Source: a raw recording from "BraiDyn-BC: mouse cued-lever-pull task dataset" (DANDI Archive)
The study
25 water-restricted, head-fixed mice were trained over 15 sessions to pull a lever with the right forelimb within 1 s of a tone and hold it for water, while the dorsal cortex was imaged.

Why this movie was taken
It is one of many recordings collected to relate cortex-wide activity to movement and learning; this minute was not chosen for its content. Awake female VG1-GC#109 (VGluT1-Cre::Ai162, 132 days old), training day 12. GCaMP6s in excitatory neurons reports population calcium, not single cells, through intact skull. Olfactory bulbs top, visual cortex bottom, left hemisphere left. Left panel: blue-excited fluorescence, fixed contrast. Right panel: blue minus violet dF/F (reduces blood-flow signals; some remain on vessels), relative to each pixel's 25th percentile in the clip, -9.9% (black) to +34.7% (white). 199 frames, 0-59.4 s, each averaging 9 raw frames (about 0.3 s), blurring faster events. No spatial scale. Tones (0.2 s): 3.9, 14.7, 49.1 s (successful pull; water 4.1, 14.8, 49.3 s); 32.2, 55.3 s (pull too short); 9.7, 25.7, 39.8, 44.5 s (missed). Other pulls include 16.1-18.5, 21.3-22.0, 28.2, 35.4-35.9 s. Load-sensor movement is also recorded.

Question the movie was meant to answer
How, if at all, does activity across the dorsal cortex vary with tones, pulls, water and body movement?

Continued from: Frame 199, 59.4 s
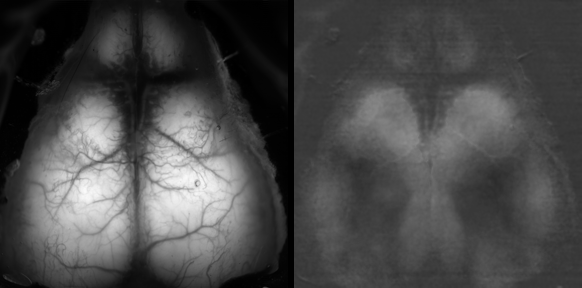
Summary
The dorsal cortex works as a linked sheet in which excitatory areas share callosal, thalamic and neuromodulatory drive, so its GCaMP6s calcium moved mostly in mirror-symmetric states. In one, anterolateral frontal and lateral somatosensory cortex, probably orofacial and whisker areas, were active (3.0, 7.8, 41.7 s). In another, paired somatosensory-parietal islands stood out as frontal-motor cortex fell (15.0, 40.8, 56.4 s), usually with visual cortex and often the olfactory bulbs. At other times retrosplenial, parietal and visual cortex took over from the front (8.7, 43.5, 53.1 s), or somatosensory cortex sank into a trough (2.4, 19.5, 59.1 s). Midline cortex sometimes acted separately, even recovering first (20.1 s).

Body movement sorted these states: the islands, visual cortex and above all the bulbs rose with the load sensor (r about 0.5, 0.5 and 0.7), whereas the strongest frontal surge (7.8 s) came when load was lowest. Only one lick contact (15.6 s) was registered, so contact licking cannot explain the repeated frontal states; whisking, small facial movements and arousal remain guesses. Raw fluorescence confirmed the rises and the 2.4 s trough, but over barrel and motor cortex much of the depth at 18-20 and 58-59 s came from the blood-flow correction.

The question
The movie answers this partly. After all nine tones the bulbs rose (mean 5.6%), and the islands rose briefly after each, by 8% on average over the second after the tone; both means exceeded those at time-shifted tones (p about 0.01). This held for successful, short and missed trials, including brief rises at 32.7 and 49.5 s, so neither pull nor water is required. In an earlier session of this mouse both areas also rose after all eight tones. However, at 14.4 s the islands rose before the tone, similar maps occurred around uncued pulls (21.9, 36.0 s), and switches at 3.0, 8.7, 43.5 and 59.4 s had no tone. No consistent left-motor excess marked right-forelimb pulls. The largest responses (15-16, 56.4 s) coincided with the largest body movements, so tone, pull, water and movement stay entangled at 0.3 s averaging and 2 s load bins.

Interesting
1. Missed tones still raised the islands and bulbs. The tone may trigger arousal or a small twitch without a pull; sounds elsewhere evoke small movements that predict activity in visual cortex [PMC9905016]. I am moderately confident of the timing, but nine tones are few. Full-rate imaging with whisker, pupil and load traces, comparing tones with and without movement, would test it.

2. The right somatosensory-parietal crescent and right motor cortex surged at 15.9-16.2 s, near a right-forelimb pull and during the strongest movement, with raw fluorescence up; the left side rose about half as much. It could report left-limb or trunk bracing. The asymmetry is clear, but it is one event. Paw tracking, limb-force sensors and somatosensory mapping could test it.

3. Front-to-back handovers were visible (8.1-8.7, 42.3-43.5, 52.2-53.1 s), yet over all anterolateral peaks posterior activity did not rise 0.9 s later more than chance. They may be one of several exits from the frontal state rather than a fixed sequence. Longer recordings with face video, then silencing of frontal cortex, would test this.

